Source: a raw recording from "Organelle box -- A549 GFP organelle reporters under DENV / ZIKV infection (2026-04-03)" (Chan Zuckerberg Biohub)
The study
Live A549 human lung adenocarcinoma cells, each well carrying one GFP-tagged organelle marker, were imaged in 3D every 6 h on a spinning-disk confocal, uninfected or after dengue or Zika virus was added.

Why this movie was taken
It is one of 9 fields from the dengue well (C2) with this marker; the collection also has 9 Zika fields (D2) and 16 uninfected fields (A2, B2), filmed so organelles can be compared across conditions. It was not chosen for what it shows. Left: GFP-tagged NCLN, an endoplasmic reticulum marker, as a maximum projection that may not span the full cell depth, shown at gamma 0.7 with fixed contrast; the brightest parts can saturate. Right: label-free phase, one plane, same field. Scale 0.352 µm per pixel. Four frames, at 0, 6, 12 and 18 h after the first; filming began a few hours after virus was added, dose not given. No channel reports which cells are infected. Cells can move, divide or detach unseen between frames; bleaching, drift and focus are uncorrected.

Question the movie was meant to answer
Do the ER reporter's distribution and brightness, and cell shape and number, change over 18 h in the dengue well, and how does this compare with uninfected and Zika wells?

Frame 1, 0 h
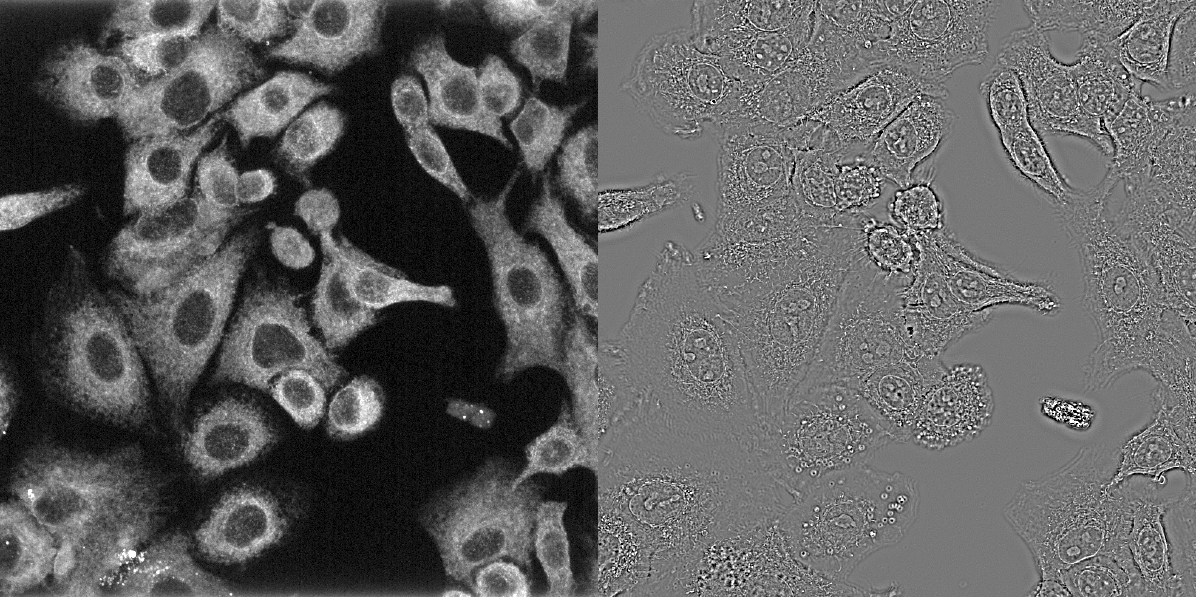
These A549 lung epithelial cells carry GFP on nicalin (NCLN), an ER membrane protein that, in other work, belongs to a complex helping ribosomes and the translocon insert multi-pass membrane proteins. Dengue depends on this same membrane: elsewhere, its polyprotein is made and threaded through the ER, which it then folds inward into replication vesicles. Those vesicles are too small to resolve here, so the experiment can only ask whether infection redistributes the reporter, changes its brightness, or alters cell shape and survival.

A few hours after virus addition, most cells keep an ordinary ER: NCLN fills the cytoplasm, is densest around the nucleus, thins toward the spread margins and leaves the nuclear interior dark. The cells form a patchy, subconfluent layer, with flat cells showing nucleoli in phase. Compact cells look brighter, probably because a thicker cell stacks more ER into the projection. Two small rounded cells in the central gap lack a clear dark nucleus; they could be dividing, loosely attached or dying. An isolated refractile body with little NCLN is probably a dead cell remnant. Bright clumps in a few cells at the lower left could be reporter aggregates or lysosomal material. None of this identifies infection, and this frame becomes the baseline.

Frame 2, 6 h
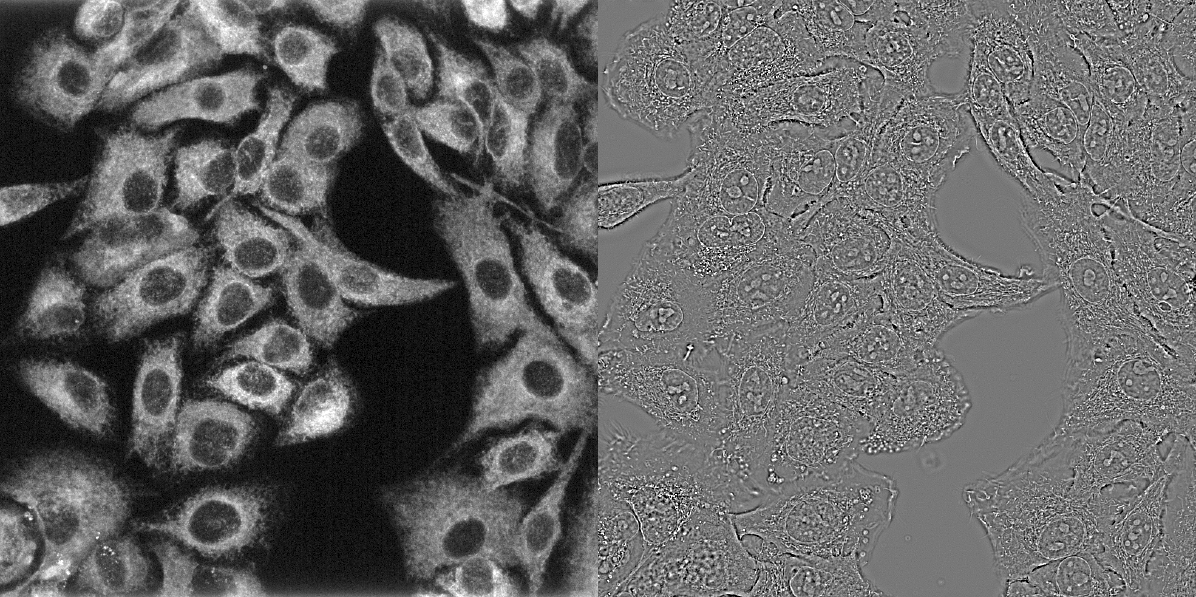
The cells are still spreading and probably proliferating, with no sign yet of dengue-driven damage. Where a few broad, flat cells lay left of the central gap, more and smaller cells now sit, each with a clear nucleus. Division probably contributed, since A549 cells cycle roughly daily, but migration could also add cells and no mitosis was caught. The two rounded cells are gone and spread cells occupy their place, which favours mitosis or loose attachment over death, although detachment remains possible. A spindle-shaped cell now reaches the cells across the gap, as expected of motile epithelial cells.

NCLN still fills the cytoplasm around dark nuclei, so the ER keeps its overall layout. The granular cell at the gap edge has its brightest ER beside the nucleus, but it was already bright at baseline. Most lower-left clumps have faded or left view, as has the refractile remnant. Early replication could proceed unseen at this resolution.

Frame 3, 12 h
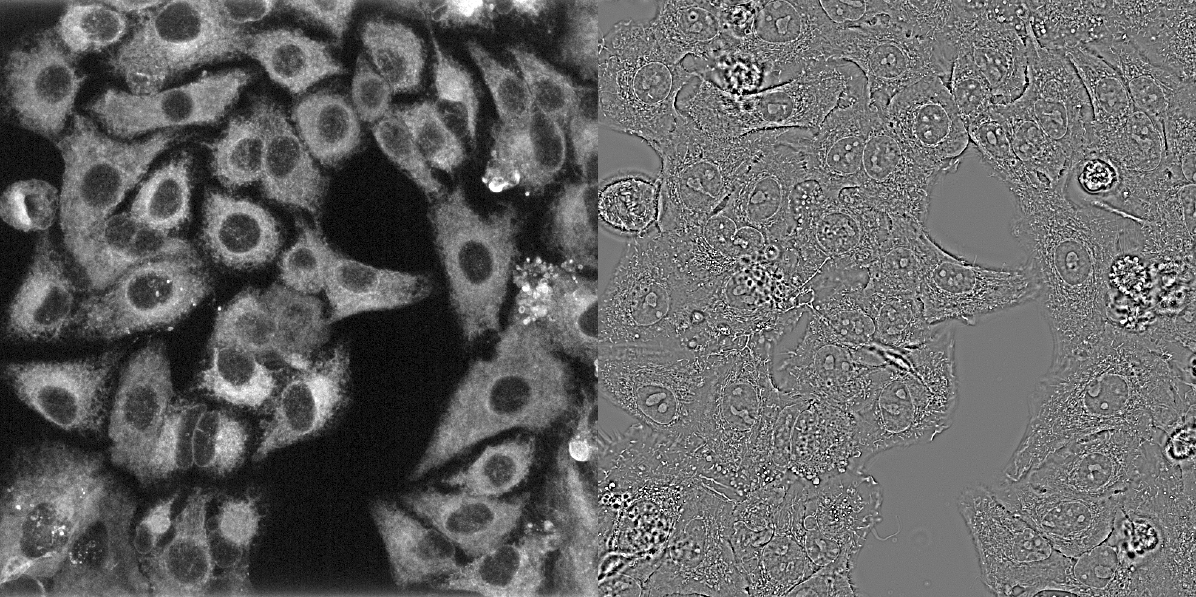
Some cells have died, and several attached ones now hold their ER massed on one side of the nucleus. Blebbed, granular refractile bodies have appeared on both sides of the gap, covering roughly 5% of the field where 6 h earlier there was almost none. Several carry bright NCLN clumps, so they come from reporter cells, though possibly from outside this field. Their fragmented look suggests apoptosis. Uninfected fields of the same experiment show far fewer at this time, so dengue is a plausible cause, but in other work fully infected A549 cells still looked normal at 28 h [PMC3966871]. NCLN specks over one nucleus, and those over lower-left cells, coincide with such debris in phase, so they probably lie on the cells.

Along the gap's lower margin, about five cells pack NCLN densely against one flank of the nucleus; one held it in a ring before, while the granular edge cell was already lopsided. Flaviviruses gather ER into perinuclear replication compartments in other cells [PMC10754076], but crowding, polarity or recent division could also do this. Two of these nuclei face each other across a thin boundary, perhaps sisters. At the left edge, where a spindle cell lay, a rounded cell holds its ER in a crescent; it could be dividing, infected or dying. Elsewhere NCLN still surrounds dark nuclei, without general ER collapse.

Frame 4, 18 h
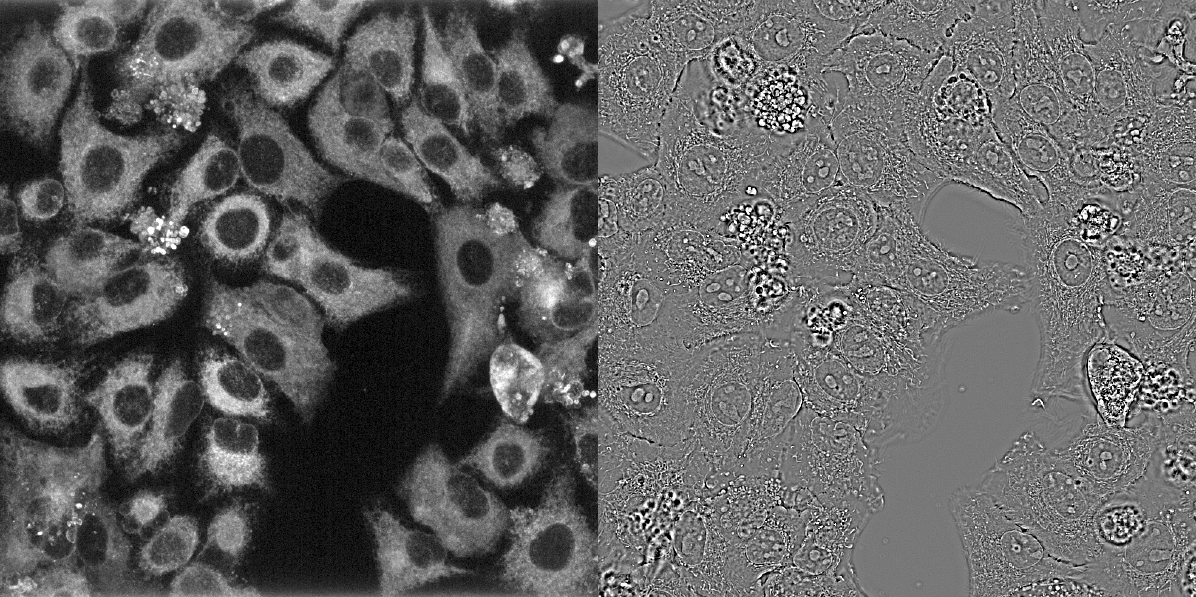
Death continues and debris spreads, while the surviving layer holds its cover of the substrate and rearranges. Refractile bodies now cover about 8% of the field, and larger NCLN-bearing clusters lie over cells left of the gap, some perhaps drifted in. Right of the gap, where a broad, flat cell stood, a shrunken body carries dense, uneven NCLN with no clear dark nucleus. It is probably the same cell, detached and condensing: its ER packs into less volume, so brightness here need not mean more reporter. The neighbouring elongated cell extends a longer tail along the gap, probably using vacated space.

The one-sided ER masses persist in several cells at the gap's lower margin, one of them beside a cleft nucleus, so this arrangement can outlast 6 h. At the left edge, a small attached cell with a clear nucleus now occupies the rounded cell's place and also has its ER heaped on one side. If it is the same cell, it survived. A second nucleated cell, cut by the field edge, could be its sister or a migrant, so division is possible but unproven.

Most attached cells still hold NCLN around dark nuclei. Their typical brightness is slightly lower than at 12 h, which bleaching or thinning could explain. Dengue could drive the deaths, but no cell is identifiably infected.

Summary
NCLN marks the ER, where nicalin helps insert membrane proteins and where, in other work, dengue makes its polyprotein and folds the membrane into replication vesicles too small to see here. At 0 h, most A549 cells held ordinary ER, dense around dark nuclei and thinning toward spread margins. By 6 h, more and smaller nucleated cells filled the region left of the gap, probably through division and migration, and the two rounded cells had been replaced by spread ones. By 12 h, blebbed, granular bodies lay on the layer, several carrying NCLN, so some reporter cells had probably died by apoptosis. About five cells at the gap's lower margin also held their ER in a dense mass beside the nucleus, and several still did at 18 h. By 18 h, debris was more widespread, and a broad cell right of the gap had probably condensed, packing its ER into a dense body. Most attached cells still kept nucleus-surrounding ER, so the layer lost cells without general ER collapse.

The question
This movie and five comparison fields answer it partly. Here the cell-covered area rises from about 62% at 0 h to 74% at 6 h and 78% at 12 h, then stays flat. Typical NCLN brightness falls by roughly a sixth over 18 h; another dengue field falls similarly, three uninfected fields change by between about +2 and -9%, and a Zika field by about -9%. Bleaching, thickness and focus could account for this, and it is no sign of general ER expansion, although dengue raised perinuclear ER signal in U2OS cells elsewhere [PMC9640912]. The clearest difference is death: refractile bodies cover about 5% of this field at 12 h and 8% at 18 h, and about 2% of the other dengue field, but under 1% of the three uninfected fields throughout. The Zika field instead shows, at 12 and 18 h, striking dense ER masses beside indented nuclei, with less debris. Uninfected cells also have some off-centre ER and lobed nuclei, and a simple measure of ER one-sidedness did not separate the wells. Two dengue fields share one well and infected cells are unmarked, so an effect of dengue is suggested, not shown.

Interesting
1. Living cells carry NCLN-bearing debris at 12 and 18 h. They may engulf dying neighbours, or fragments may merely stick to them. The association is clear but uptake is uncertain. Inspecting the z-stack, adding a membrane dye and pH-sensitive debris label, and imaging every few minutes would separate these.

2. Several cells near the lower edge of the gap mass ER on one side of the nucleus at 12 and 18 h. Flaviviruses concentrate ER in perinuclear replication compartments in other cells, shown mainly for Zika, where these rose from 16 h after infection, and reported for dengue too [PMC10754076]. The stronger masses in the Zika field fit that, but a lopsided cell at the gap edge at 6 h and off-centre ER in uninfected cells keep polarity, crowding or recent division open. Staining for dsRNA or NS3 after imaging, alongside a second ER marker, and scoring cells blind across wells would test it.

3. Lower-left cells carry bright NCLN clumps over coarse phase granules at 0 h, only faint specks at 6 h, and bright specks at 12 and 18 h that coincide with refractile debris. The early clumps may be ER-derived material in lysosomes or reporter aggregates; the later ones are probably overlying fragments, so they need not be one structure. LAMP1 co-labelling and z-sections would help.

